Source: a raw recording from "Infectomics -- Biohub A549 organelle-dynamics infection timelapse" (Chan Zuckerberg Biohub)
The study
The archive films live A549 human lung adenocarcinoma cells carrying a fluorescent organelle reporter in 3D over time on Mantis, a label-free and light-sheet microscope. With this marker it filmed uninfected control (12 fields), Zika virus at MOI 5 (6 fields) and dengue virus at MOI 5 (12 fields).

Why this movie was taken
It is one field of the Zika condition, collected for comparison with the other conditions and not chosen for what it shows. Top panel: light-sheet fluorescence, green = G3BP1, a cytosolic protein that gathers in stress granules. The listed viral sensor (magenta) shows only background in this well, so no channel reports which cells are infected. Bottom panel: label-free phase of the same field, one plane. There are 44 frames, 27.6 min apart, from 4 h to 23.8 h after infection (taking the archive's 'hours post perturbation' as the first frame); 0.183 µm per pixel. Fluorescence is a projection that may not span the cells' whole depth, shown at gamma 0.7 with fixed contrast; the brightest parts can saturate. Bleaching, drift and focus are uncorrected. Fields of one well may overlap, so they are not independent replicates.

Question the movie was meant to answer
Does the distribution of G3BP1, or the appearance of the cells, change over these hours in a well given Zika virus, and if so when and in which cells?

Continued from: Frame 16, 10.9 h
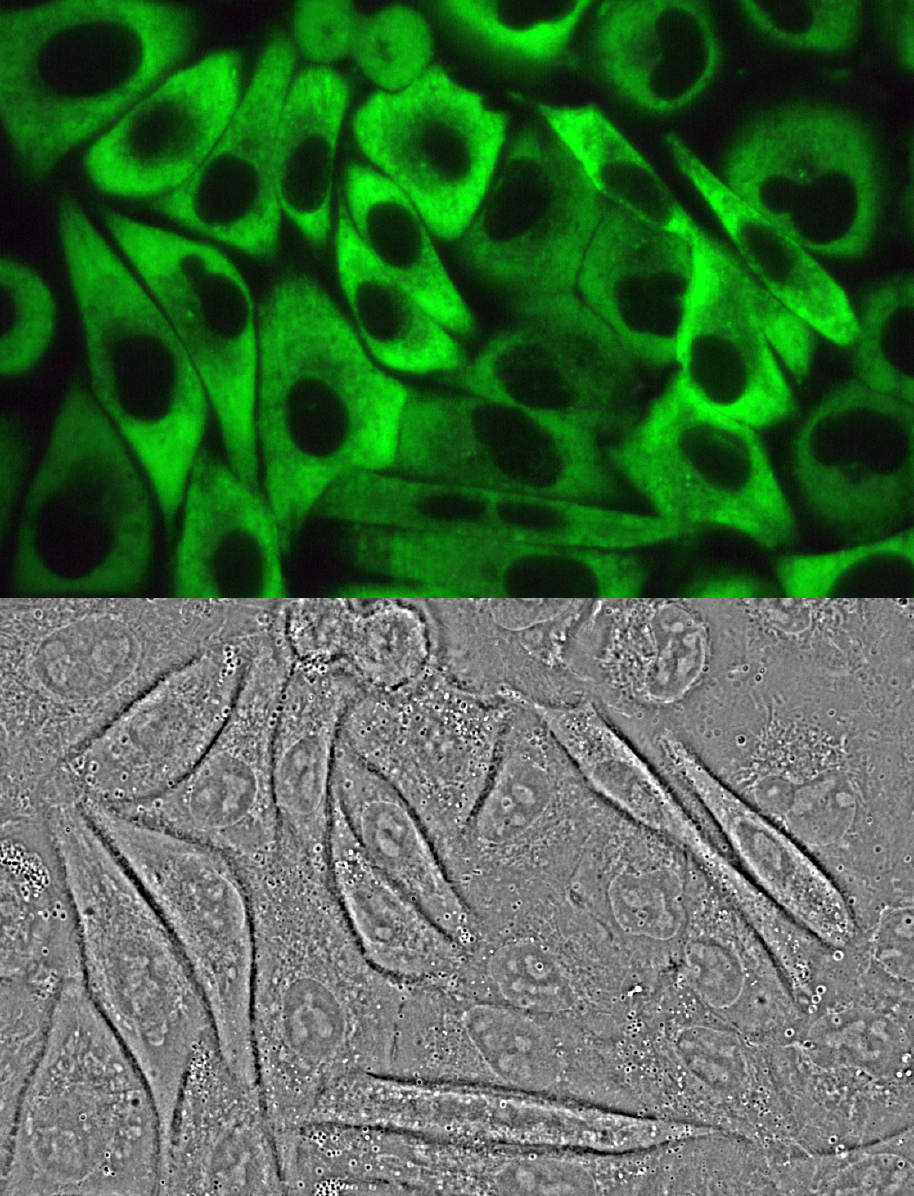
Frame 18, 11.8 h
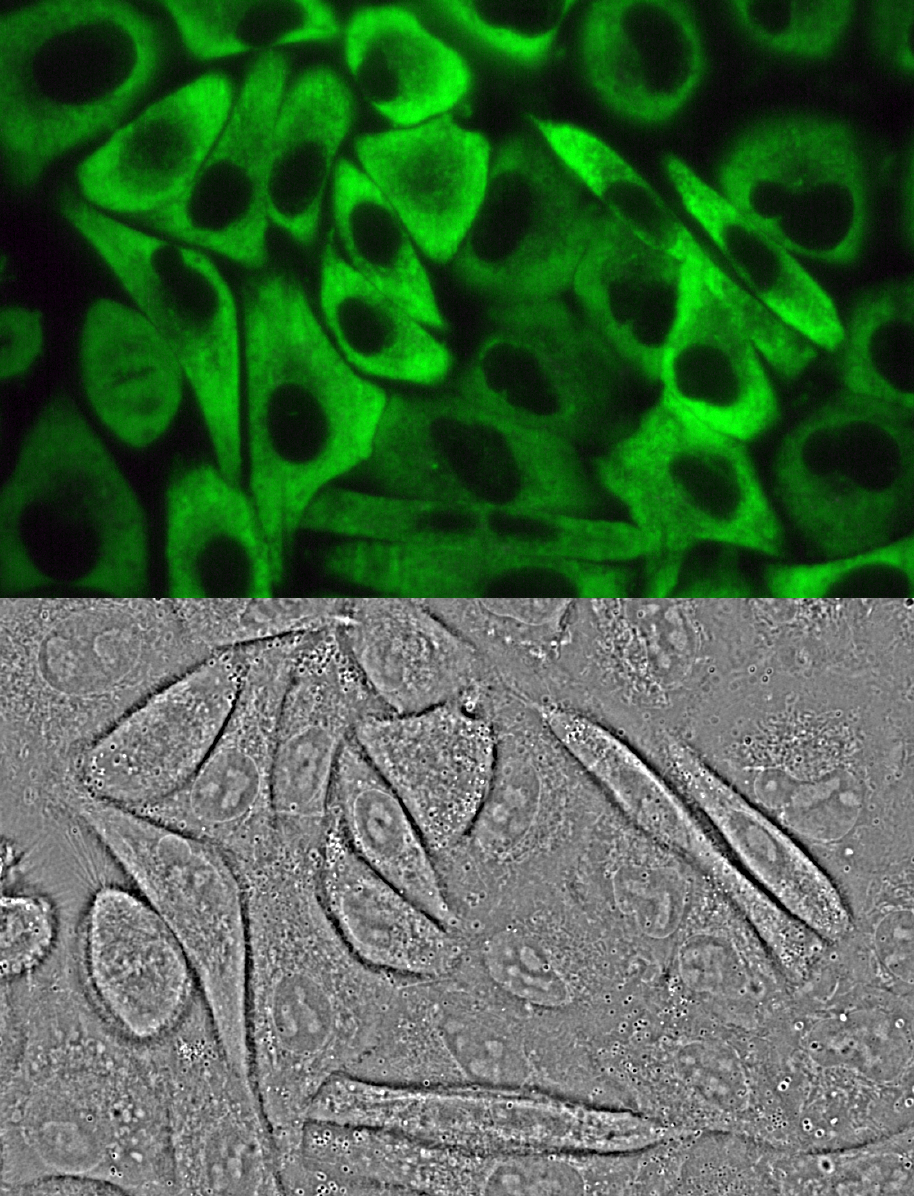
The long spindle cell beside the cell with the lobed nucleus has entered mitosis. It was spread with an intact nucleus at 11.4 h. By 11.8 h it is a smooth oval whose nuclear void has filled with G3BP1, leaving only a dim slit across its short axis, probably a metaphase plate that excludes the protein. Fine lines fanning from its former tip are probably retraction fibres, which in other dividing cells preserve adhesive anchors for respreading. A cell at the field's edge also rounded and shrank, perhaps dividing, but it is cut off.

The upper-edge daughters have returned to G1. One flattened and the other rebuilt a nuclear void by 11.4 h, then respread. The triangular neighbour contracted rather than continuing to broaden. Its nuclear void has nearly vanished and its rim is refractile, suggesting mitotic entry, although thicker cytoplasm overlapping the nucleus could look similar.

G3BP1 otherwise stays diffuse, apart from isolated faint specks, with no recognizable viral effect.

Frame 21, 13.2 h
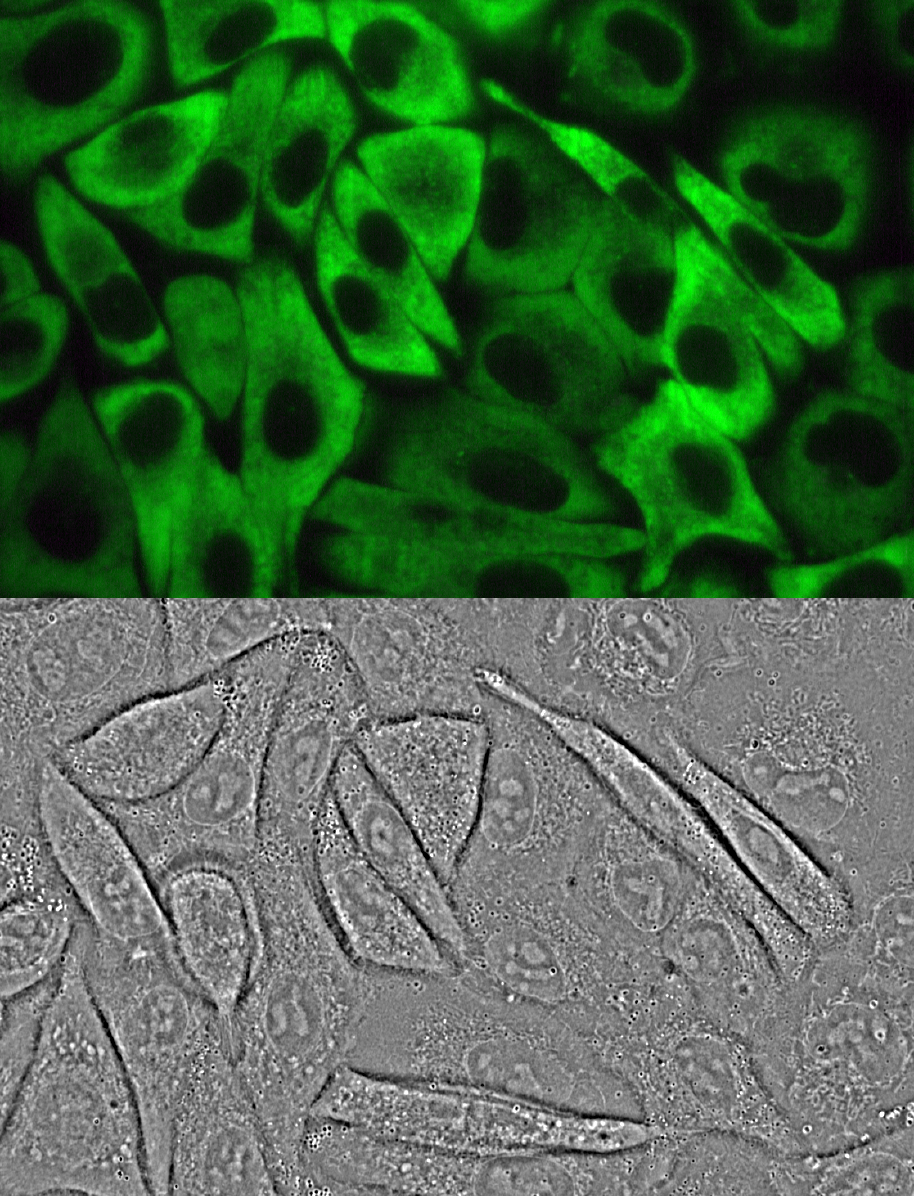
The long spindle cell has completed division, confirming its dim slit as a metaphase plate. By 12.3 h, two daughters lie along its former long axis, each with a compact, bar-like void that swells by 13.2 h as the nucleus decondenses and keeps importing protein while excluding G3BP1. Each daughter extends away from its sister, one toward the earlier fan of fibres, so retained adhesions may have guided respreading. The intermediate zone beside the upper daughter's nucleus recurs from earlier divisions and may be clustered organelles. The edge cell also appears to have divided.

Their neighbour with the lobed nucleus now follows: it shortened by 12.7 h, then rounded into a teardrop with retraction fibres as G3BP1 filled its nuclear space. Its faint central dimming probably marks condensed chromosomes.

The triangular cell remains angular and undivided, so thick cytoplasm over its nucleus now explains its hazy void better than mitosis. The longer paired spindle cell extends a thin process. G3BP1 stays diffuse, without convincing granules.

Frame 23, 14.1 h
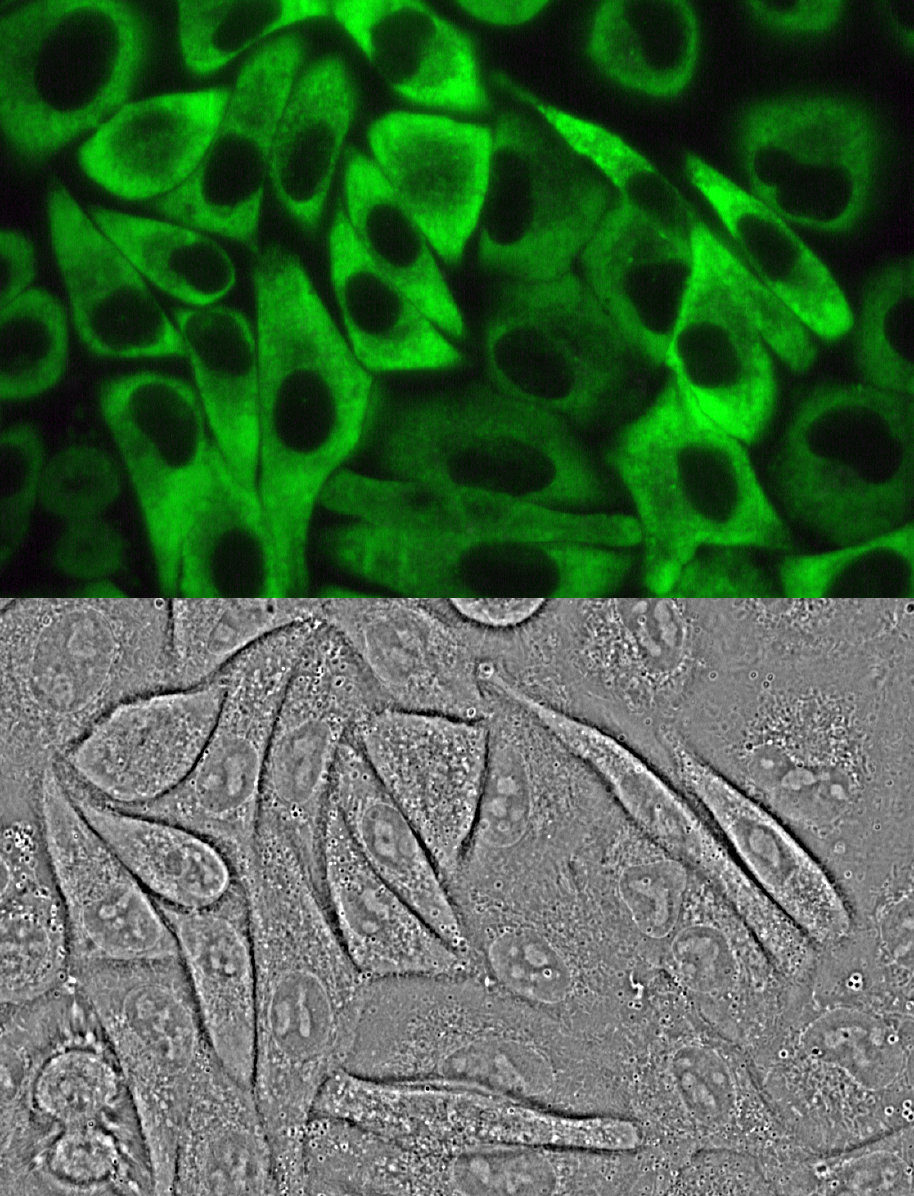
Two more divisions run to completion, so the proliferative machinery is still working at 14 h. The rounded teardrop cell had already cleaved by 13.7 h. Its two daughters have compact, indented nuclear voids that become larger and smoother by 14.1 h as nuclei re-form and expand, keeping G3BP1 out. The daughters elongate in different directions, one wedging beside the earlier-divided spindle cell and the other filling the gap below it. An intermediate zone again lies beside the new nuclei, while the one in the neighbouring spindle cell is fading, so it looks like a transient post-mitotic arrangement, perhaps clustered organelles.

The dim, spread cell farther down goes faster still: its nuclear void is lost by 13.7 h, and by 14.1 h it is two round daughters joined at a furrow. Small protrusions around them are probably retraction fibres and cortical blebs; G3BP1 is weak, partly because the cells were dim already.

The triangular cell still has not divided. G3BP1 forms no convincing granules, with no evident viral effect.

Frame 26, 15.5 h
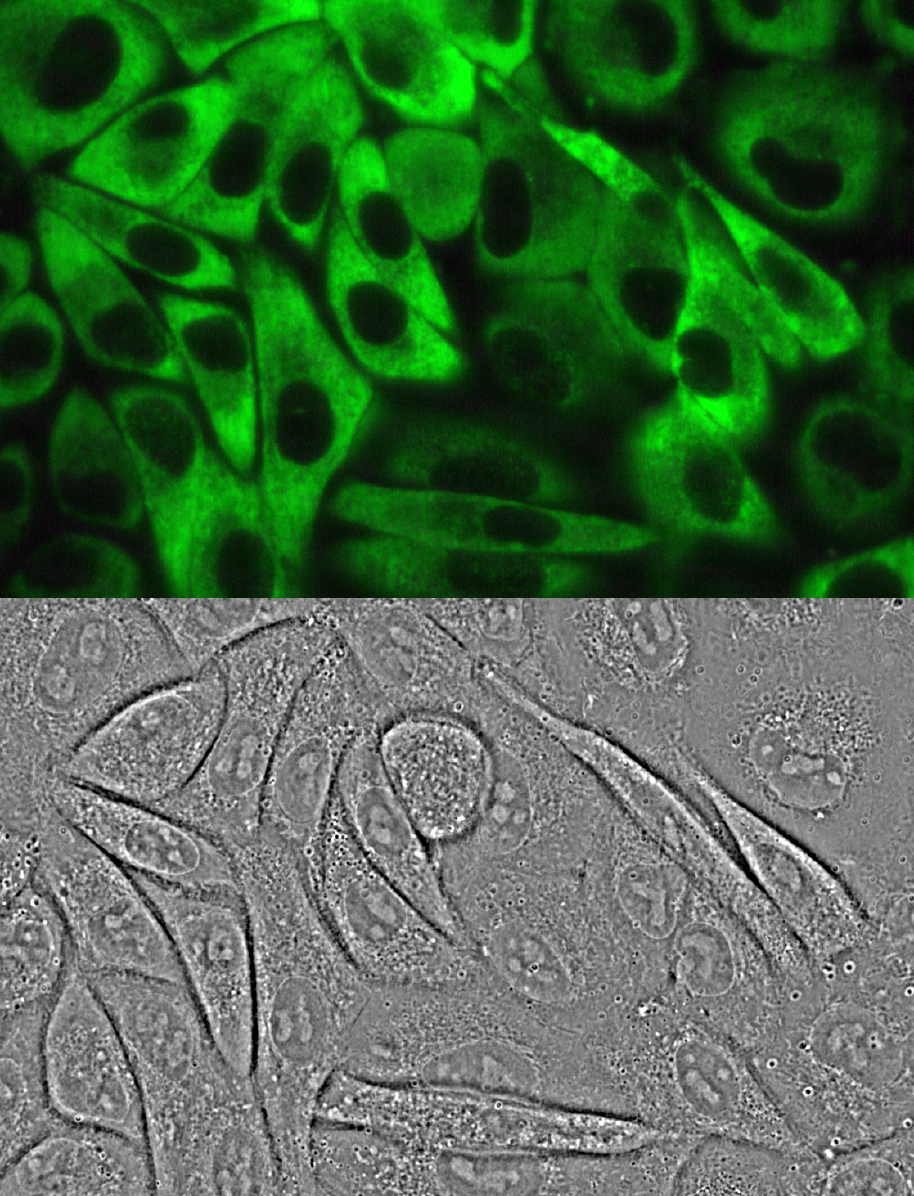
The triangular cell has probably entered mitosis at last, well after its hazy void first suggested this at 11.8 h. It stays angular through 15.1 h, then within one interval becomes a smooth, refractile ball. G3BP1 fills it evenly and looks dimmer, as expected once the envelope opens and the protein mixes into nuclear space. Rounding before death remains possible until daughters appear, but there is no blebbing.

The dim furrowing pair had respread with rebuilt nuclei by 14.6 h, confirming a fast mitotic exit. The oval cell near the upper-left group regains a clear nuclear void by 15.1 h, probably as it flattens.

At 15.5 h the flat cells' thin margins fade and specks appear over one nucleus, while the lower spindle cell's nucleus emerges. A higher optical section explains these together better than G3BP1 loss or granule assembly. The mottled spindle tip probably reflects organelles excluding G3BP1. No convincing stress granules or viral damage appear.

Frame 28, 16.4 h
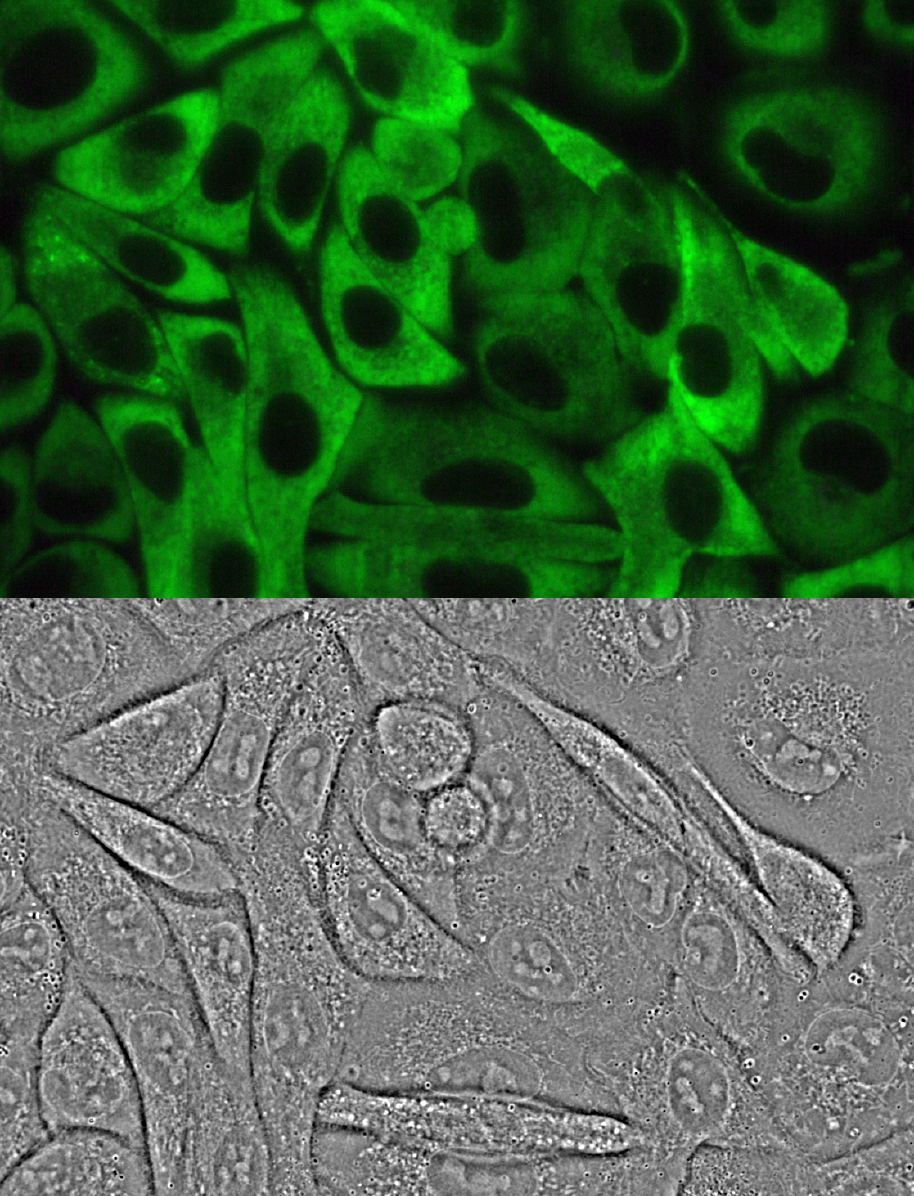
One spread cell left of the dividing group has probably assembled stress granules, the first convincing G3BP1 condensation here. At 16.0 h its cytoplasm was diffuse, strongest at the two ends; by 16.4 h bright foci stud both ends and the nuclear margin. The signal in its upper end falls by about a third while the whole field dims by only about an eighth, which fits recruitment of existing protein, although thinning of that end could add to it. Its nucleus and nucleoli remain intact and it stays spread, so mitosis or death does not explain this. PKR sensing viral RNA is a plausible trigger, but other stresses are possible and infection is unconfirmed. Its neighbours stay diffuse, so the response is cell-autonomous so far.

The triangular cell was furrowing at 16.0 h and is now two daughters, confirming mitosis; the lower looks smaller, through unequal cleavage or depth. The right-hand spindle cell shortens into a refractile club with a hazy nuclear void, either mitotic entry or thickening.

The flat cells' margins return as the lower spindle's nucleus disappears without rounding, supporting the focal explanation for 15.5 h.

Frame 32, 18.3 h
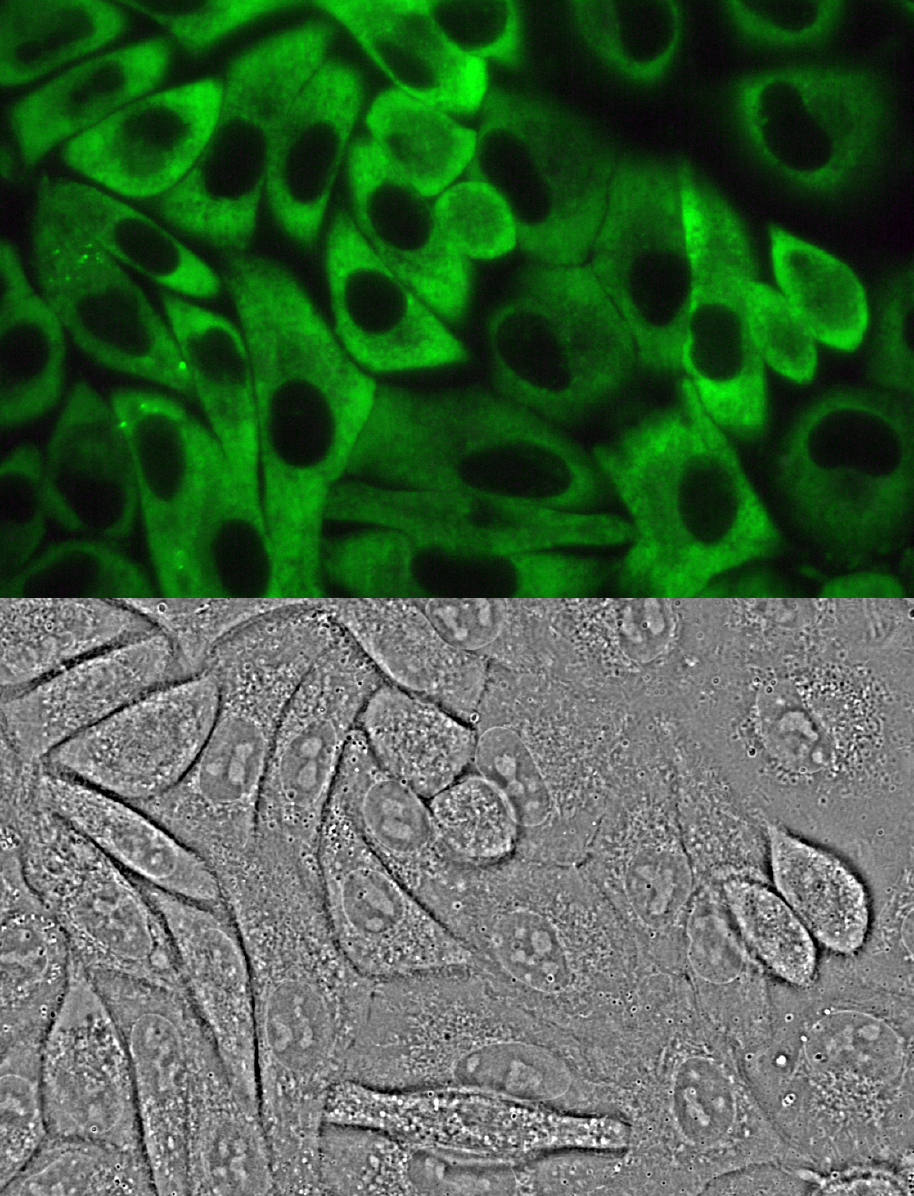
G3BP1 condensation is no longer confined to one cell. The first granule-bearing cell keeps scattered foci throughout, weakest at about 17.4-17.8 h and clearer at its upper end by 18.3 h, so its response persists but varies through remodelling, partial dissolution or focus. By 17.8 h the adjoining spread cell below also has foci beyond its nucleus, several still present at 18.3 h. Two neighbours now make probable stress granules, compatible with spreading infection or independent antiviral signalling, but a shared local stress could do the same. Both keep intact nuclei, and most cells stay diffuse.

Division continues: the upper-left cell loses its nuclear void by 17.4 h, furrows by 17.8 h and yields two elongated daughters with rebuilt voids. The triangular cell's lower daughter enlarges, weakening the case for unequal cleavage.

The club-shaped cell never clearly divides, favouring thickening. The compact cell now beside it is probably the long spindle cell, which released its upper end and contracted abruptly between 17.8 and 18.3 h, rather than a daughter.

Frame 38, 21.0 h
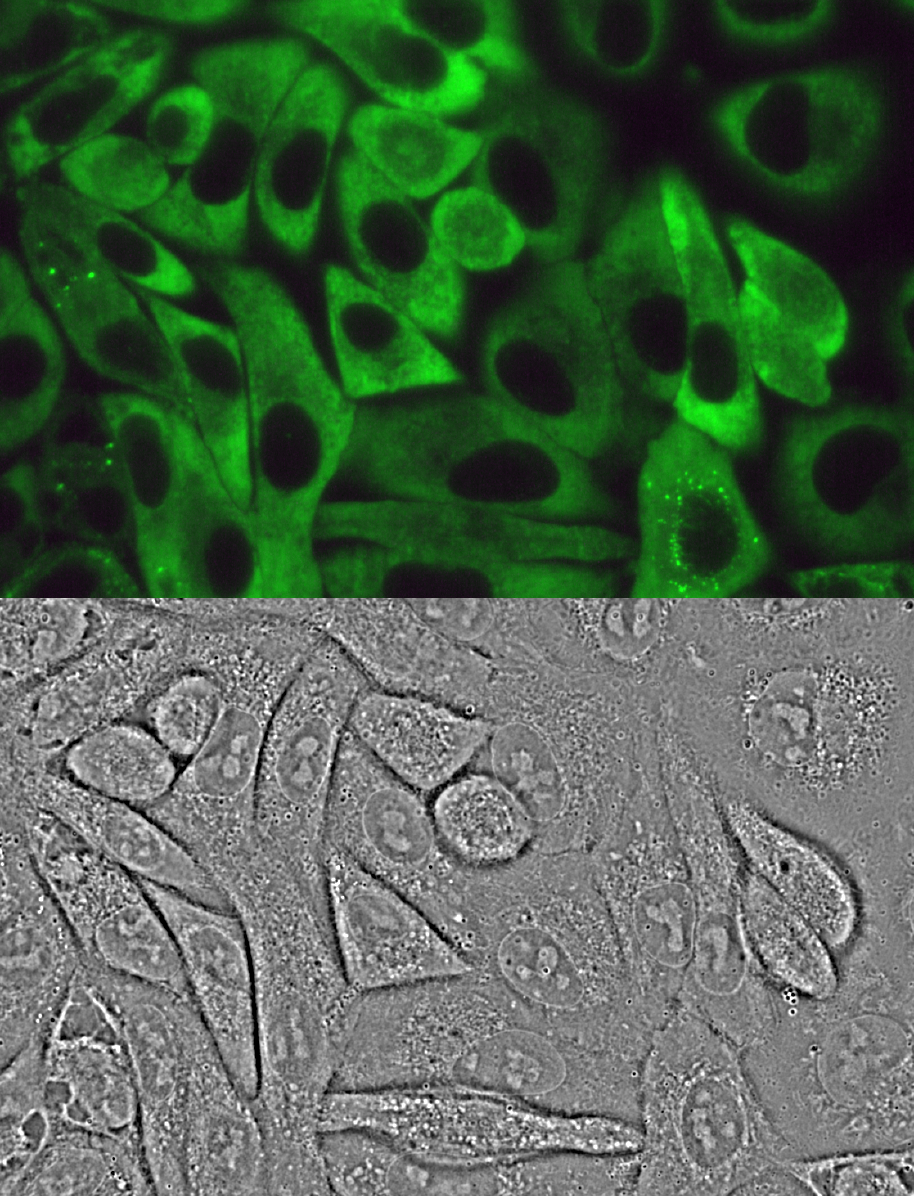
Stress-granule assembly is now appearing in separate parts of the field, and vacuolation accompanies it in some cells. The spread cell below the bright, narrow spindle cell on the right keeps G3BP1 diffuse through 18.7 h, then fills with about 30 small foci by 19.2 h. These later gather around its intact nucleus and persist to 21.0 h, probably through transport and fusion. Such abrupt condensation fits a translation-arrest threshold being crossed. Its distance from the first responders argues against one local stress, though infection remains unconfirmed.

The first granule-bearing cell now holds fewer, larger foci beside vacuoles. A dim spindle cell below it begins to vacuolate at its tip by 18.7 h and is strongly vacuolated, with clear foci, by 19.2 h; a cell in the lower left corner adds foci from about 20.1 h. A cell in the lower right corner is also vacuolated by 20.1 h. In other work, Zika causes ER-derived vacuolation and paraptosis-like death (PMC6971992); that is plausible here, but death is not seen. The spread cell beside the vacuolated spindle has lost most of its foci.

Most cells stay diffuse, and an upper-left cell rounds at 19.7 h and divides by 20.1 h, so the damage is selective.

